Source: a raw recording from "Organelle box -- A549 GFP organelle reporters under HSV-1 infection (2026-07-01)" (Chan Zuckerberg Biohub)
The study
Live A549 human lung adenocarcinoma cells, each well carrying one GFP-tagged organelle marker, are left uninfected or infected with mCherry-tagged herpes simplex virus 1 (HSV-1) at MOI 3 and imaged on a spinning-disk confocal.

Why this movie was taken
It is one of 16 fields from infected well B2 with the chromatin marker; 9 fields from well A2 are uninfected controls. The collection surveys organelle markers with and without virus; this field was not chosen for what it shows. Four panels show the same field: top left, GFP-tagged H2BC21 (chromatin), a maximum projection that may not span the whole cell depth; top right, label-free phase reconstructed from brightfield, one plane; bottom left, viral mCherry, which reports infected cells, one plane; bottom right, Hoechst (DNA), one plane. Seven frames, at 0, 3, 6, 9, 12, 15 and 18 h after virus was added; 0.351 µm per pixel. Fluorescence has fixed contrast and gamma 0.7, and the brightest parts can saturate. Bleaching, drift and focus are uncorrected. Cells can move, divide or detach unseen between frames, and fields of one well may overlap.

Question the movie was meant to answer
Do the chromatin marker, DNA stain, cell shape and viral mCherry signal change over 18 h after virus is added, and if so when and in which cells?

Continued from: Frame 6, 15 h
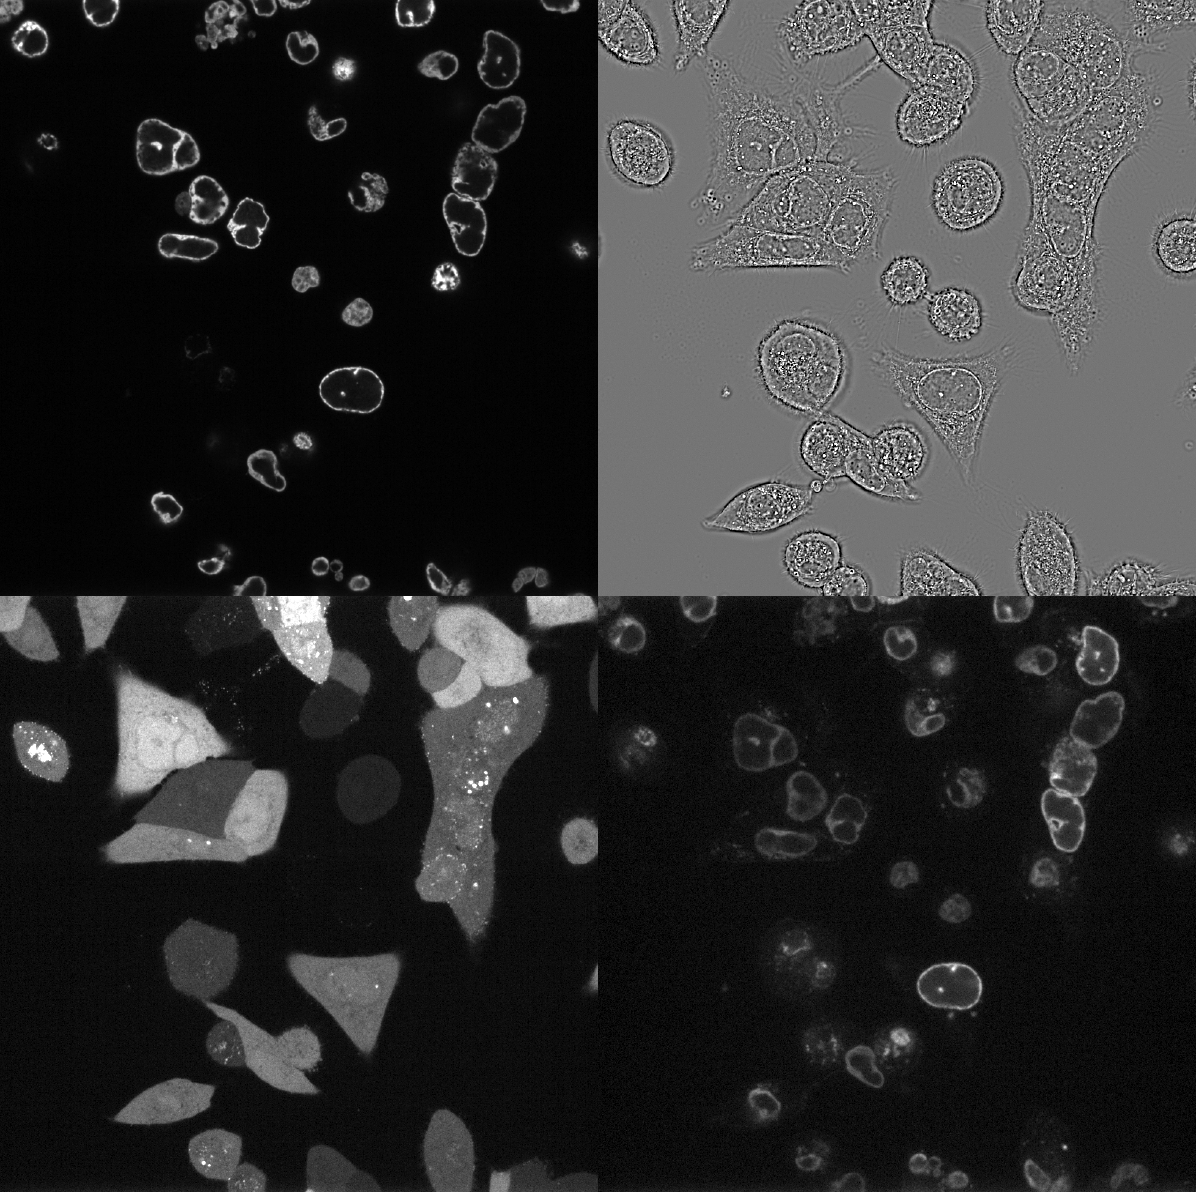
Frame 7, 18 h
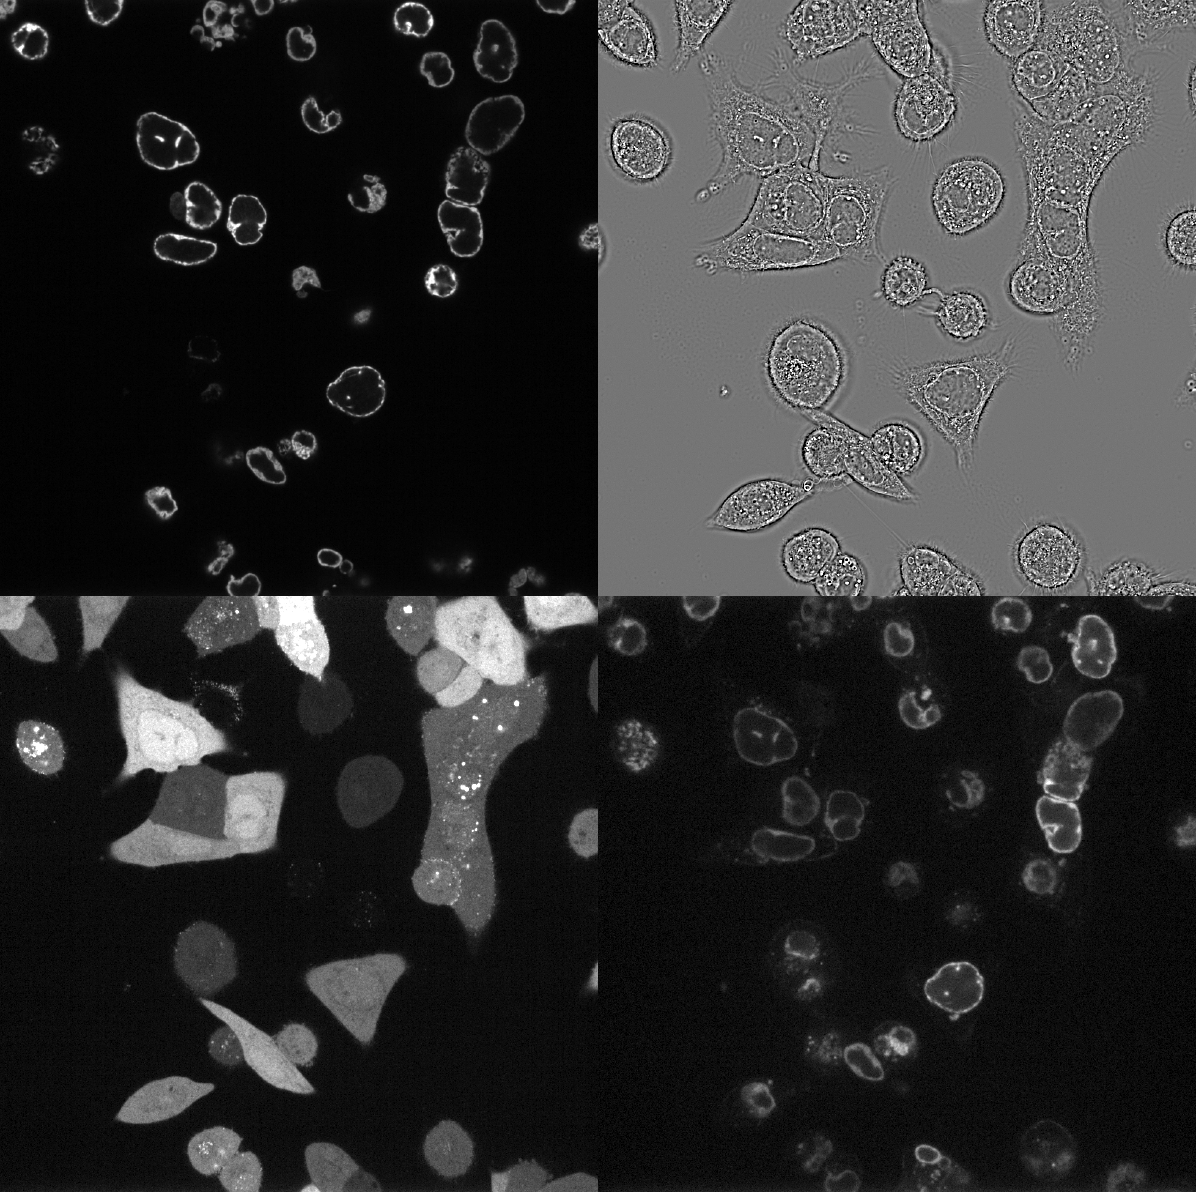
Late infection is now mostly consolidation: chromatin partitions are breaking down inside already remodelled nuclei. In the brightest cell of the cluster, the chromatin wall between two nuclear lobes has gone, leaving one rimmed space with short bars inside, as expected if separate replication compartments merge. Its mCherry is still only about 1.2 times higher over the nucleus than beside it, so reporter has not gathered there strongly. The triangular cell's chromatin rim has become more irregular and beaded.

Fusion is not supported for the spindle cell and its round neighbour: their levels differ again across a clear edge. The puncta-rich body still holds one even level around three nuclei, one of them grainy, so a syncytium remains the likeliest reading there, though the brighter round cell on its lower side stays distinct.

The daughter cells are still linked by a thin bridge and have diffuse mCherry barely above background, but now carry more peripheral specks. Similar specks line the thin footprint left between cells near the cluster, so they are possibly attached virus. The upper daughter's chromatin has become notched, with a small separate piece, perhaps early remodelling or a missegregated fragment. Near the bottom, an elongated infected cell has rounded and its chromatin is dim and patchy, suggesting late cytopathic damage, though focus could contribute.

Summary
In other work, HSV-1 replication compartments coalesce in the nucleus and displace host chromatin to its rim, from about 4 h in Vero cells and later in B cells (PMC6832731). This movie fits that sequence, though no viral marker labels the compartments. At 0 h the A549 cells were mostly spread, with chromatin filling their nuclei and no mCherry. By 3 h one weakly tagged nucleus had a chromatin rim, and some cells were retracting. At 6 h several cells had faint mCherry, many with large chromatin-free spaces, and the sheet had pulled apart. By 9 h about two thirds of nuclei were in mCherry-positive cells, and by 15 h nearly all. From 12 to 18 h the reporter brightened, and many nuclei enlarged into thin chromatin shells. A few cells with little or no mCherry rounded with condensed chromatin; one divided and another appeared to fail. Most infected cells stayed attached at 18 h, so nuclear takeover preceded any widespread lysis here.

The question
Yes for chromatin, viral signal and, at field level, shape. The chromatin marker and Hoechst change together, from filled nuclei (0 h) to holes (6 h) and rims (9 to 18 h), mostly in mCherry-positive cells. mCherry is first clear at 6 h, widespread at 9 h and brighter by 15 to 18 h. Two other fields of this well follow the same timing. In three uninfected fields mCherry never appears and nearly all nuclei stay filled. Their cells stay spread and multiply, covering about 65% of the field at 0 h and 88% at 18 h, while this field falls from about 73% to 55%. Retraction therefore goes with the infected well, though within it mCherry-negative cells round too, so shape is a poor marker for single cells. Hoechst dims in the uninfected fields as well, so dimming is not evidence of infection. Three-hour spacing blurs the order of events, and there is only one well per condition.

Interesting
1. Chromatin remodelling can precede strong reporter signal. The triangular cell had a chromatin rim at 9 h with faint mCherry, and the cluster's dimmest cell opened by 15 h while still dim. Reporter brightness may lag or vary independently of replication. Fairly confident; test with a labelled ICP8 or ICP4 and frames every 15 minutes.

2. In the brightest cluster cell, the chromatin wall between two nuclear lobes was still present at 15 h and gone at 18 h. Merging replication compartments could explain it. Its mCherry was about 1.2 times higher over the nucleus from 12 h on, which thickness alone might give. Moderately confident, since focus could mislead; test with a lamin marker, z-stacks and photobleaching of nuclear mCherry.

3. Cells with little mCherry entered mitosis-like states with mixed outcomes: one divided by 15 h, while one blebbed with two chromatin masses at 9 h and was a single cell with a many-lobed nucleus at 12 h. In other work, viral ICP0 breaks down centromeres and stalls cells in early mitosis, leading to division without chromosome segregation (PMC3447814), and cells infected near mitosis express viral genes poorly (PMC5750403). That could explain both the failure and the low reporter; uninfected cells did divide normally. The daughters' specks at 18 h may be virus from neighbours. Low confidence; test with a centromere marker and faster frames.

